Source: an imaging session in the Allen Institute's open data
# When the mouse stops, visual cortex fires between the pictures

For 35 minutes a mouse ran on a disc and worked for water, while familiar pictures flashed on a screen. Then, within about a minute, she stopped. The pictures kept coming for another 25 minutes, so the same 63 excitatory neurons in her primary visual cortex met the same stimuli in two very different states.

Most of these cells became more active when she stopped, and they changed when they fired. During running they fired mainly while a picture was on and were nearly silent in between. At rest they also fired in the empty gap before the next picture. Activity late in that gap rose about eightfold in the bulk of the population. Meanwhile the three cells that had reported the pictures most dependably began to fail. The circuit produced about as much activity as before, but less of it said what was on the screen.

## The circuit and the experiment

The cells lay 175 micrometres deep, in layer 2/3, in a field about 400 by 350 micrometres. Excitatory cells in this layer receive visual input largely from layer 4, excite one another, and send their output to other cortical areas. Local inhibitory cells keep their firing sparse. Other work shows that running steadies their membrane voltage and makes their visual responses stand out from background activity (Bennett and colleagues, 2013, Neuron).

The cells carried the calcium indicator GCaMP6f and were imaged 31 times a second. Activity here means calcium transients, sharp rises in a cell's fluorescence beyond that of the surrounding mesh of axons and dendrites, the neuropil. Such imaging misses most single spikes (Huang and colleagues, 2021, eLife), so a transient is probably a short burst, and a silent cell may still be spiking a little. Five cells produced more than 400 transients each. The other 58, called the sparse cells below, each produced fewer than 150.

The mouse, a 103-day-old female, had seen the eight natural pictures in 15 earlier sessions. A picture appeared for 250 milliseconds, followed by 500 milliseconds of grey, and repeated until it changed to another. Licking after a change earned water. About 4% of flashes were omitted. Five minutes of grey screen preceded and followed the task, and a 30-second film, shown ten times, ended the session.

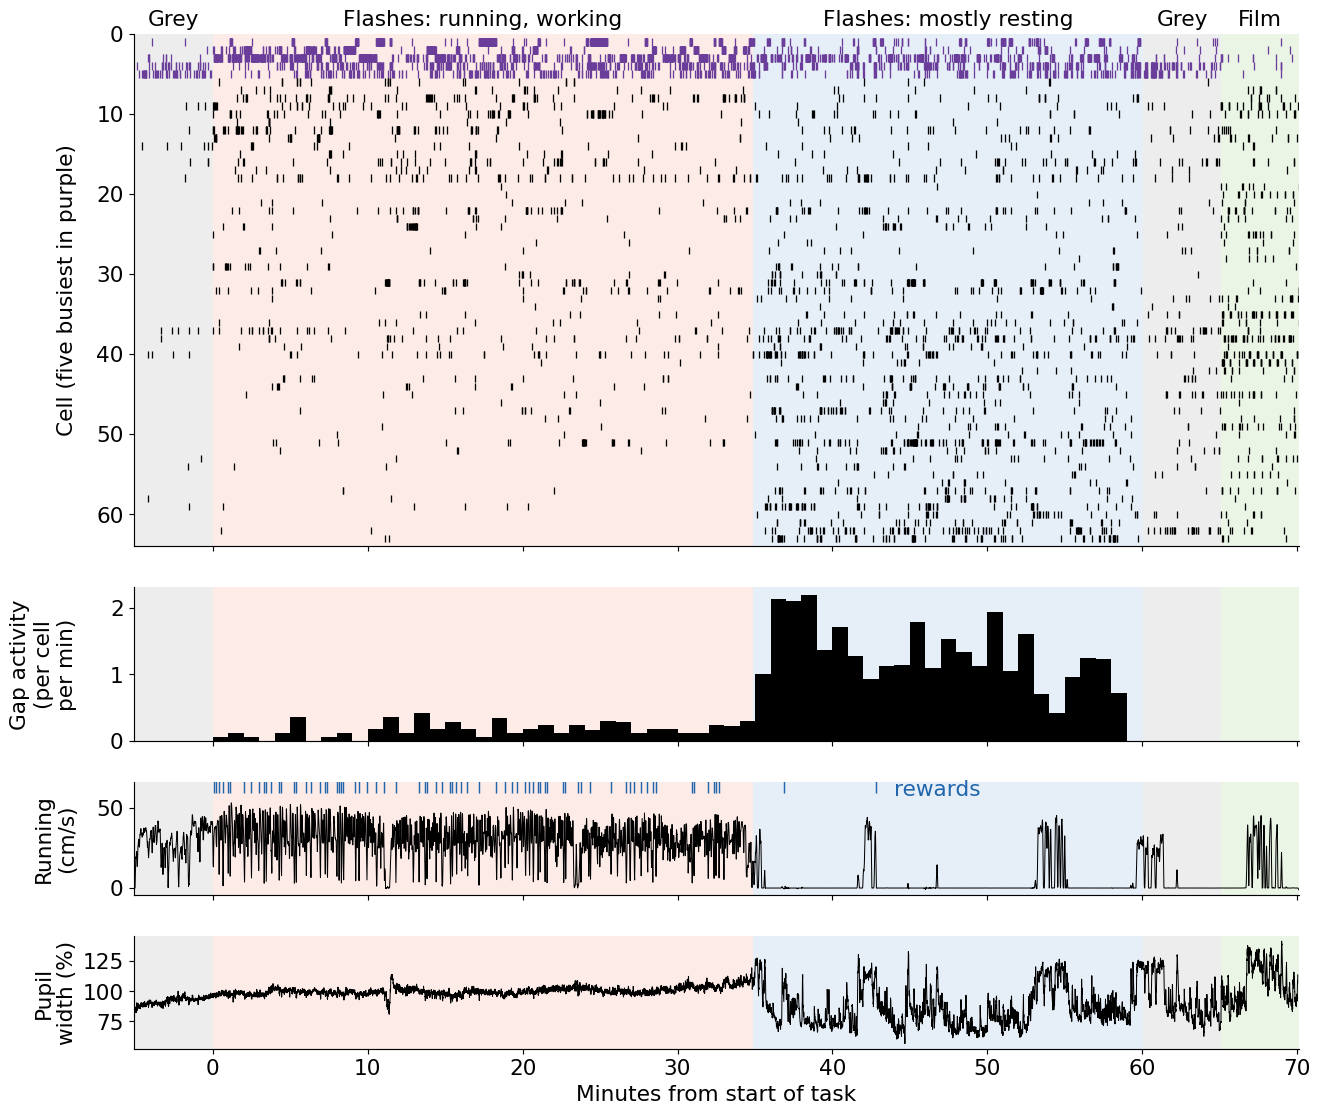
Each tick in the top panel is a transient, with the sparse cells ordered by how much they favoured the later part of the task. During the first 35 minutes the mouse ran at about 35 centimetres a second and caught 67 of 111 changes. She was an impulsive worker, also licking after about 20% of ordinary repeats and on 10 of 17 test trials with no change. Afterwards she caught 2 of 133 changes. At rest her pupil was 21% narrower and her eyelids about a quarter less open. "Running" below means the early working period, and "rest" means later stretches with neither running nor licking. A few late bouts of running help to separate state from elapsed time. All measurements come from this one field in one mouse.

## 1. During running, three cells supply most of the response

Pictures drove 23 of the 63 cells above chance, but very unequally. Three cells answered their preferred picture on 90% to 98% of flashes. The other 20 answered their best picture on a median of 3% of flashes, and none exceeded 15%. The three reliable cells produced 67% of all transients during pictures. An average flash recruited 0.8 of the 63 cells, and 38% of flashes recruited none.

The most reliable cell was almost a perfect detector. It fired to 98% of 320 flashes of one picture and to 0.2% of flashes of the other seven. Its transients rose about 130 milliseconds after onset, with a scatter of less than 30 milliseconds. The second was also selective, but the third was broadly tuned, answering three other pictures on 30% to 62% of flashes. From the whole population's response to one flash, the picture could be identified 52% of the time on held-out trials, where chance is 12.5%. The three reliable cells alone gave 40%, more than the 29% from the other 60 together.

Familiar pictures are known to recruit fewer and more selective excitatory cells than new ones in this task (Garrett and colleagues, 2020, eLife). The likely mechanism is a high effective threshold, set by inhibition, which only a close match between picture and receptive field can cross reliably. This session had no new flashed pictures, so it cannot say how much of the sparseness was learned.

## 2. Rest fills the gap between pictures with activity

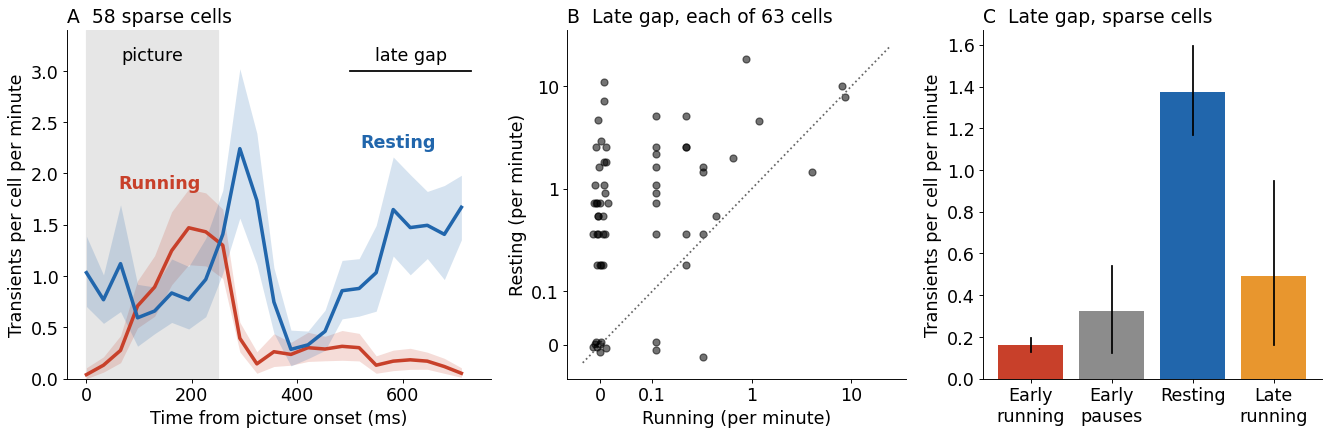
During running, the sparse cells produced 1.05 transients per cell per minute during the picture. In the late gap, roughly the last quarter second before the next flash, they produced 0.16. At rest the order reversed, with 0.91 during the picture and 1.37 in the late gap (panel A; bands and bars show 95% intervals). This eightfold rise is four- to sixfold if fainter events are also counted. The share of their transients that fell during the picture dropped from 69% to 26%, about what random timing would give.

The change was widespread. Late-gap activity rose in 49 of the 63 cells and fell in 6 (panel B), and it rose after each of the eight pictures. With the five busy cells included, the rise was about fourfold. Total activity over the whole flash cycle barely changed, from 1.4 to 1.6 transients per cell per minute, because the busy cells lost much of what the others gained. Identification of the picture fell from 52% to 38%.

Slow drift of the microscope is a poor explanation. Gap activity jumped within about a minute of the stop, while baseline brightness changed by a median of 1%. It also partly reversed: during the late running bouts it fell to 0.49, against 1.21 in the neighbouring rest (panel C).

Yet a brief stop was not enough. When the mouse paused during the working period, usually for a second or two while licking, gap activity was only 0.32. Nor did pupil size explain everything. At rest, gap activity fell from 1.52 with the narrowest pupils to 0.93 with the widest, but late spells of fidgeting or licking with a fairly wide pupil left it at 1.37. The gap was quietest when running, alertness and work came together, and this session cannot fully separate them.

The probable mechanism is the return of slow, shared swings in membrane voltage, which carry cells over threshold without a stimulus. In keeping with this, three or more sparse cells fired in the same resting gap 25 times, against about 9 expected from independent cells seeing the same pictures. A large survey of mouse visual cortex likewise traced better coding during running to greater reliability, and proposed reduced voltage fluctuations as its cause (Christensen and Pillow, 2022, Nature Communications).

## 3. At rest, pictures leave a lull and a rebound, and two leave a burst

The resting gap had a definite time course. About 50 milliseconds after the picture vanished, the sparse cells reached their highest rate of the cycle, 1.58 transients per cell per minute against 0.27 during running. This burst belonged to a few cells and pictures. Six cells had significant offset responses. Two pictures, a quarter of the resting flashes, evoked about 70% of the offset activity, and the other six left almost no burst. One cell produced 54 offset transients at rest, 52 of them after those two pictures, and none in 2,437 flashes during running.

About 150 milliseconds after offset, the population fell to a rate of roughly 0.3. By about 330 milliseconds after offset it had rebounded fivefold, and it stayed high until the next flash. The rebound exceeded the 0.61 seen at rest on the prolonged grey screen, which suggests that the flashes provoked some of it, although that grey period came later in the session.

The rebound carried a faint trace of the picture. Late-gap activity identified the picture 20% of the time at rest, above the 15% reached by the best shuffle. During running identification was at chance, although two busy cells favoured the gaps after particular pictures. One reliable cell fired in the gap after 25% of resting flashes of its preferred picture, mostly about 520 milliseconds after onset. It did so after 4% of other pictures at rest, and after fewer than 1% of preferred flashes during running. This echo was no more likely when the cell had fired to the picture itself, so it probably arose from the cell's inputs and not from its own earlier burst.

The rebound was just as large after the six pictures that left no burst. A reasonable guess is that every picture leaves a spell of inhibition, from which the cells then recover. Visual stimuli, especially familiar ones, can trigger 3 to 5 hertz voltage oscillations in this area, even in aroused mice (Einstein and colleagues, 2017; Gao and colleagues, 2021; both Journal of Neuroscience). The timing here would fit, but one lull followed by a plateau does not establish an oscillation.

## 4. Rest affects each reliable cell differently

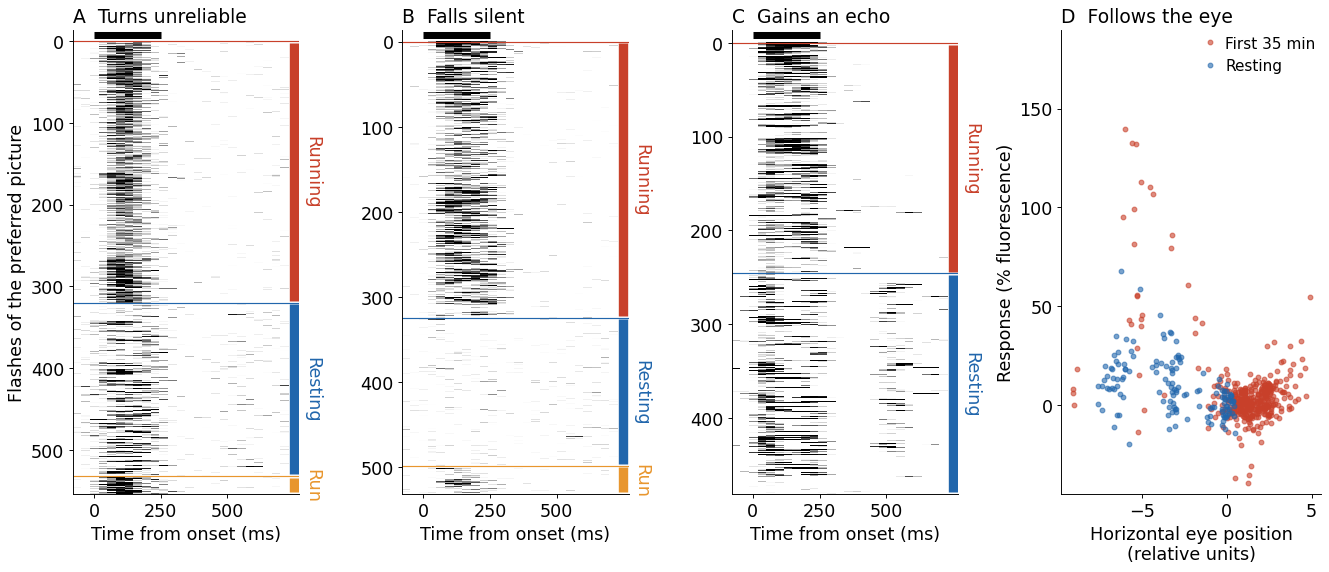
In panels A to C each row is one flash of a cell's preferred picture, dark marks show rising calcium, and the black bar marks the picture. Late running bouts are in orange.

The near-perfect detector became erratic (A). Its response probability fell from 98% to 54%, and its variability relative to its mean response tripled. Within rest it answered 41% of flashes with the narrowest pupils and 68% with the widest. When the mouse ran again, it answered all 22 flashes. The second cell almost switched off (B), falling from 90% to 4%, then recovering to 70% of 33 flashes in late running. The third fell only from 90% to 71% and gained the echo described above (C), but answered its three lesser pictures on under 10% of flashes. Plausibly these cells lose a steady depolarisation that comes with alertness, so that only their strongest inputs still cross threshold.

The eyes offer a rival explanation, because gaze shifted when the mouse rested. For a fourth cell this was probably the main cause (D). Its response probability rose from 7% during running to 33% at rest, which looks like a preference for rest. But even in the first 35 minutes it answered 84% of flashes when the eye was turned to one side, and 5% otherwise. At rest the corresponding figures were 53% and 2%. The eye presumably brought a suitable feature into its receptive field.

Resting gap activity stayed high with the eyelids nearly fully open, and with horizontal gaze near its running position (1.52). At that gaze the second cell still answered only 8% of flashes. However, the eye also shifted vertically throughout rest and shifted back in late running, so gaze could account for both that cell's silence and its recovery.

## 5. Preferences hold while responses fade

Of 13 picture-driven cells with at least five responses in each half of the running period, 12 preferred the same picture in both halves. All three reliable cells kept their best picture at rest, even the one that nearly fell silent.

Response strength was much less stable. From the first to the last third of the running period, the population's response fell from 1.01 to 0.64 transients per flash. One cell went from answering 18% of flashes of its picture in the first half to 1.5% in the second, with no dimming of its baseline. Another fading cell dimmed by a quarter, so focus drift probably contributed, as may a 15% slowing of running.

Responses also adapted over seconds. The near-perfect detector's response halved between the first flash of a series and flashes beyond the fortieth, reached in two long series, yet it still fired on 98% of those late flashes. Across the population, a changed picture evoked only about 1.2 times the summed transient amplitude of later repeats. Caught and missed changes evoked similar activity, 0.85 and 0.76 transients per flash. These cells mainly reported which picture was present. Fixed input connections would account for their stable preferences, with synaptic depression or accumulating inhibition reducing the strength.

## 6. One suppressed cell signals missing pictures

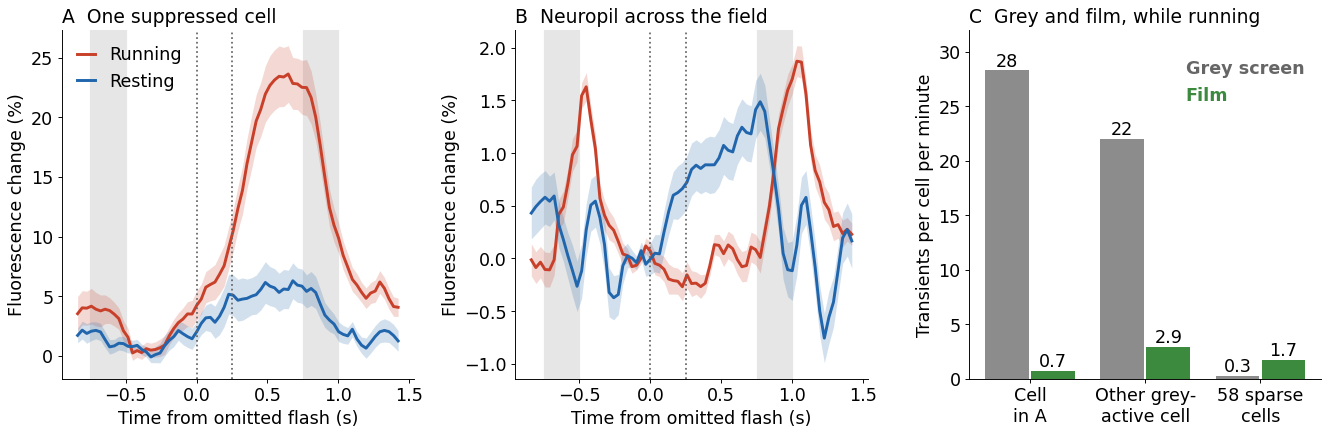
Pictures suppressed two cells during running and seven at rest, in the sense that these cells fired significantly less during the picture than over the rest of the cycle. One of them dropped from about 8 transients a minute in the late gap to 1 during the picture. When a flash was omitted during running, its rate climbed to 48 a minute (panel A; dotted lines mark the missing flash, grey bands the real ones). It fired on 46 of 86 omissions, against 5% of ordinary cycles, and was the only cell with a significant omission response in that state. At rest it fired on just 8 of 73 omissions.

The surrounding tissue did the opposite (B). During running, omissions left the neuropil flat and the sparse cells almost silent, at 0.10 transients per cell per minute. At rest the neuropil brightened by 1.2% and the sparse cells kept firing at 1.09, no more than in an ordinary gap. The tissue's bulk signal would thus miss the one cell that signalled omissions during running.

That cell need not be predicting anything. Its calcium began rising before the flash was due and went on rising when no picture came to interrupt it. Its omission rate did exceed its 10 to 28 a minute on prolonged grey during running, which suggests a rebound on top of release from suppression. Electrical recordings in this task also find uninterrupted ramps through omissions in visual cortex (Nitzan and Buzsáki, 2025, Science Advances). Although excitatory, the cell behaves like VIP interneurons, which ramp up between familiar pictures (Garrett and colleagues, 2020) and inhibit other inhibitory cells. One guess is that they release it from inhibition when the mouse runs and the screen is blank.

## 7. Grey screen and film bring out different cells

With no stimulus and the mouse running, the circuit was nearly silent. In the opening five minutes, 46 of 63 cells produced no transient. Two cells produced 66% of all activity: the omission cell and one other, 290 micrometres away. Both fired heavily during a minute of running in the second grey period, at 28 and 22 transients a minute. During running in the film, they fell to 0.7 and 2.9, while the sparse cells rose about sixfold (panel C). The film apparently suppressed the very cells that dominated on a blank screen, although the second had answered one flashed picture on 27% of running flashes. Suppression by contrast is known in this layer, notably in VIP cells (Millman and colleagues, 2020, eLife).

The state difference also appeared without flashes. On grey, the sparse cells produced 0.09 transients per cell per minute in early running, 0.29 in late running and 0.61 at rest. The cells most active on resting grey tended to be those most active in resting gaps, with a rank correlation of 0.56. The match to picture responses during running was 0.31, though the difference between these correlations was uncertain. Part of the gap activity is therefore probably ordinary spontaneous activity, timed by the flashes.

The film, seen mostly at rest, drove 23 cells repeatably. Only 9 were among the 23 driven by pictures during running, about the overlap expected by chance. Three cells fired 7 to 8 seconds into the film on at least eight of ten showings, although none had produced more than three transients during all 4,605 flashed pictures. Their long silence most likely meant that the eight pictures lacked the feature or motion they needed.

## What this circuit does

In this mouse, layer 2/3 represented familiar pictures through a few dependable cells and many that fired rarely. Which picture a cell preferred was largely stable. Whether and when it fired depended heavily on the animal's state. During running and work, the background was so quiet that a burst from most cells usually meant that a picture was on the screen. At rest, the same cells fired at least as often on the blank screen as during the pictures.

